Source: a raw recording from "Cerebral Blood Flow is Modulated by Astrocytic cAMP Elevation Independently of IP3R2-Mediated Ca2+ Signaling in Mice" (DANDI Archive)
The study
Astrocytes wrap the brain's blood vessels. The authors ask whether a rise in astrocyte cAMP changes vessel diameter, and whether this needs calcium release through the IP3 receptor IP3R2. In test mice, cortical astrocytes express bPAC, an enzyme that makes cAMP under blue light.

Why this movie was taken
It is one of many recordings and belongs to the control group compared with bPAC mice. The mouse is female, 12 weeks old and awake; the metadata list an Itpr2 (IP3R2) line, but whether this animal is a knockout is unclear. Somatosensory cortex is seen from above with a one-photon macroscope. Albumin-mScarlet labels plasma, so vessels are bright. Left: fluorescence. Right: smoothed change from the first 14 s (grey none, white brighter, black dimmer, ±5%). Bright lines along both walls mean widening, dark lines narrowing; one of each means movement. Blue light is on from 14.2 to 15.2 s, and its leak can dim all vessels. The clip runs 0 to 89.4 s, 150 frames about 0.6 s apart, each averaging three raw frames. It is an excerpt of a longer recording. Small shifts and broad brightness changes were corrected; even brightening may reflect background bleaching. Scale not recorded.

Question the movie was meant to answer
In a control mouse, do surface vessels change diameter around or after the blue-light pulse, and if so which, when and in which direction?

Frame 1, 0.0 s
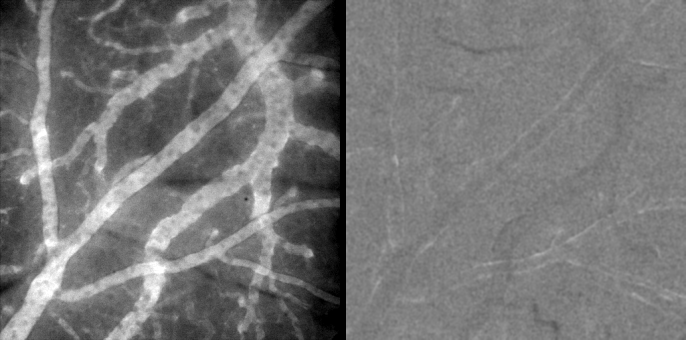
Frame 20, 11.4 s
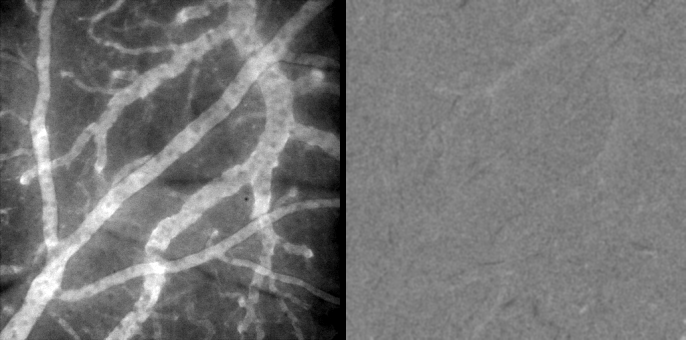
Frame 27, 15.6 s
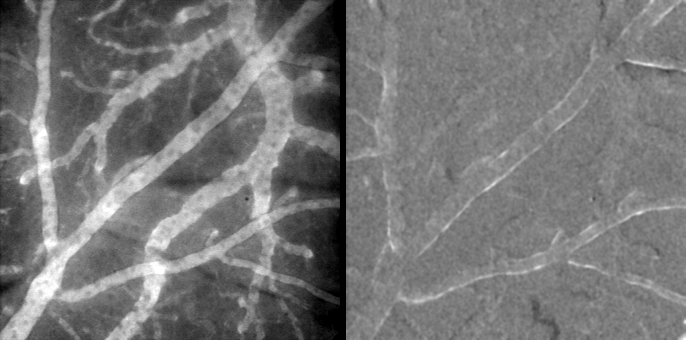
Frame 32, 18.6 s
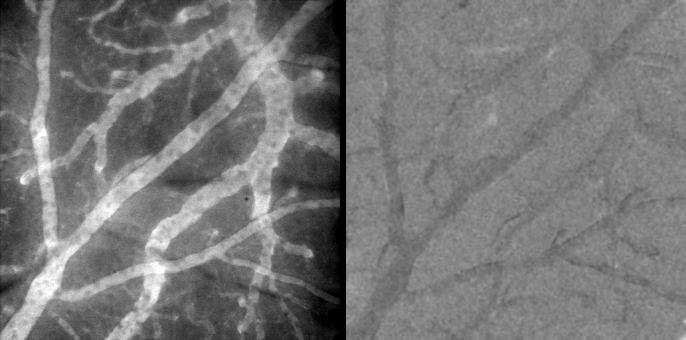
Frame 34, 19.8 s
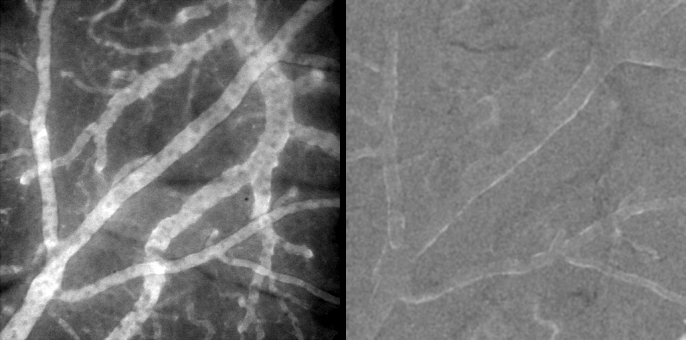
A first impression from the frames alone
Veins repeat the arterial brightness swings one frame (0.6 s) later, before and after the light, without changing width. Seen: arteries and veins dim or brighten through the whole lumen at different moments. At 12.6 s only the veins are dark, at 18.6 s mainly the arteries, and at 86.4 s the veins are bright while the arteries are near neutral. The notes give a fixed artery-first order of one frame and a correlation of about 0.7. Paired vein wall lines are absent, so this is a change in lumen signal, not calibre. Inference: a fluctuation in red-cell or plasma content may pass from the arterial to the venous side, in which case the lag would be a label-free estimate of surface transit time. Focus drift and bleaching should affect both vessel types together. Aliased heartbeat or breathing is the main rival, because those phases can also differ between arteries and veins.

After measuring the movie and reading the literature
Brain veins echo artery brightness half a second later
In three of six recordings of awake mice, the plasma glow inside surface brain veins repeated faint flickers of nearby arteries about 0.3 to 0.7 seconds later, but whether something in the blood is really being carried across was not tested.

Blood reaches the cortex through surface arteries, crosses capillaries and leaves by surface veins. Here plasma is fluorescent, and the first reader noticed vein lumens repeating the arteries' brightness swings a frame later. This holds: in the main movie 14 of 14 artery dips and 13 of 13 peaks have a same-sign vein change in the next frame. It is not a clean step, because the vein swing is larger there than in the same frame in only 8 of 14 dips and 10 of 13 peaks. Frames 21-22 and 32-33 show it by eye, with arteries then half recovered.

Before the tests that matter for meaning: no bolus, oximetry, ECG, breathing trace or raw fast frames is available, so cause is untested. Two runnable tests of transport were not clean. Arteries show no consistent downstream delay. Along veins, 2 of 4 paths show a rising lag, one is inconclusive and one falls; in the main vein, removing artery light leaves only about 0.1 s of rise, with an unstable fit at one end.

What is seen is firm. The pooled correlation one frame later is 0.65, above 5,000 phase-randomised surrogates. Sub-frame delay is 0.52 s, alike before and after light. A delay map separates the two interlaced trees. Division by broad brightness can distort same-frame correlations but not create an order; three-frame averaging treats all vessels alike, and excerpting cannot order them. Vein narrowing was not found; width changes below about 1.5% are not excluded.

Two of five other movies repeat it, in two other mice: 0.64-0.70 s (bPAC) and 0.28-0.42 s (control). Their pre-light windows gave no reliable lag. Two were not testable and one had no signal.

A change carried with the blood is my leading reading, at about 0.4. A late-arriving flow or pressure disturbance is almost as likely: the swings are hardly smeared, and below 0.3 Hz the lag falls nearly to zero. Aliased breathing or heartbeat is unlikely but open.

The source paper was not in the open collection. The nearest paper opened, PMC11249390, measures pial artery-to-vein delay with injected dye; spontaneous lags are debated in fMRI (PMC7673396). What remains new is seeing the order without injection, in 3 of 6 movies. Calling the lag transit time is not established.

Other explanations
1) A flow or pressure disturbance reaching veins late by compliance, changing brightness by red-cell arrangement or volume: about 0.35. For: near-simultaneous arteries, gain near 1, small non-significant artery narrowing at dips, negative vein lobe, low-frequency lag near zero. Against: half a second is long for a pressure wave (PMC7673396 cites 0.2 s in humans); vein does not narrow. Untested: no velocity or pressure trace.
2) Aliased heartbeat or breathing: about 0.1. Against: irregular dips (1.2-15.6 s apart), broad coherence, contiguous three-frame averaging should damp 2-12 Hz (inference), different lags at equal sampling. For: phase intercept is non-zero; binning by two halves the main lag to 0.26 s, though the unbinned 0.12-0.4 Hz band gives 0.32 s. Untested without ECG/breathing.
3) Local neurovascular response: about 0.07 for the fast part, more likely below 0.3 Hz. Artery-width-regressed signal still gives 0.66 at +1.
4) Processing, averaging or excerpting: about 0.04. Division by broad brightness couples regions (tissue vs artery -0.77 at lag 0) but instantaneously, and can distort same-frame correlations; averaging three frames treats all vessels alike and cannot order them; excerpting cannot either.
5) Focus, drift, bleaching, light leak: about 0.04. They act together or by rows; the lag map follows vessels and is present pre-light in the main movie.

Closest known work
Nearest opened: PMC11249390 (passages): artery-to-vein transit time in pial vessels of anaesthetised mice by FITC-dextran bolus. Same: artery-first order, vessel-level delay. Differs: injected tracer. Left as new here: the order appears in spontaneous fluctuations of a steady plasma label in awake mice.
PMC7673396 (opened, passages): resting-state fMRI lag; argues lag reflects local haemodynamic response and not transit. Same debate; human BOLD, seconds.
PMC6547182 (tried, not open; known only by title): fMRI arterial signal predicts blood transit time. Probably closest in principle.
PMC12424765 (opened, passages): spontaneous arterial desaturations in mice, most without apnoea; a possible carrier, no cortical imaging.
PMC9606131 (opened, passages): liver-secreted plasma labels; passages concern dye comparison and vessel width, no lag.
PMC10487464 (opened, passages): same preparation, arteriole diameter only.
PMC11931294 (abstract only): artery and vein haemodynamics with locomotion by 2D-OIS.

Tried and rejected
Chance: rejected by phase-randomised, time-reversed, cross-movie and circular-shift nulls. Row/shutter effect: rejected by the vessel-following map. One-frame artefact: other mice give 0.3-0.7 s at the same sampling. Artery width as main driver: width-to-vein correlation at most 0.36 in size, or 0.29 at +1, against 0.69 for lumen in the same pair. Half-maximum vein width: anticorrelated with lumen (-0.84), replaced by a mode fit, which still anticorrelates. Arterial downstream delay: looked for, not found consistently (-0.06 to +0.08 s main; -0.13 s in rec_16130357). One fixed delay at all frequencies: rejected. Venous gradient as proof of transport: weakened by the crosstalk test.

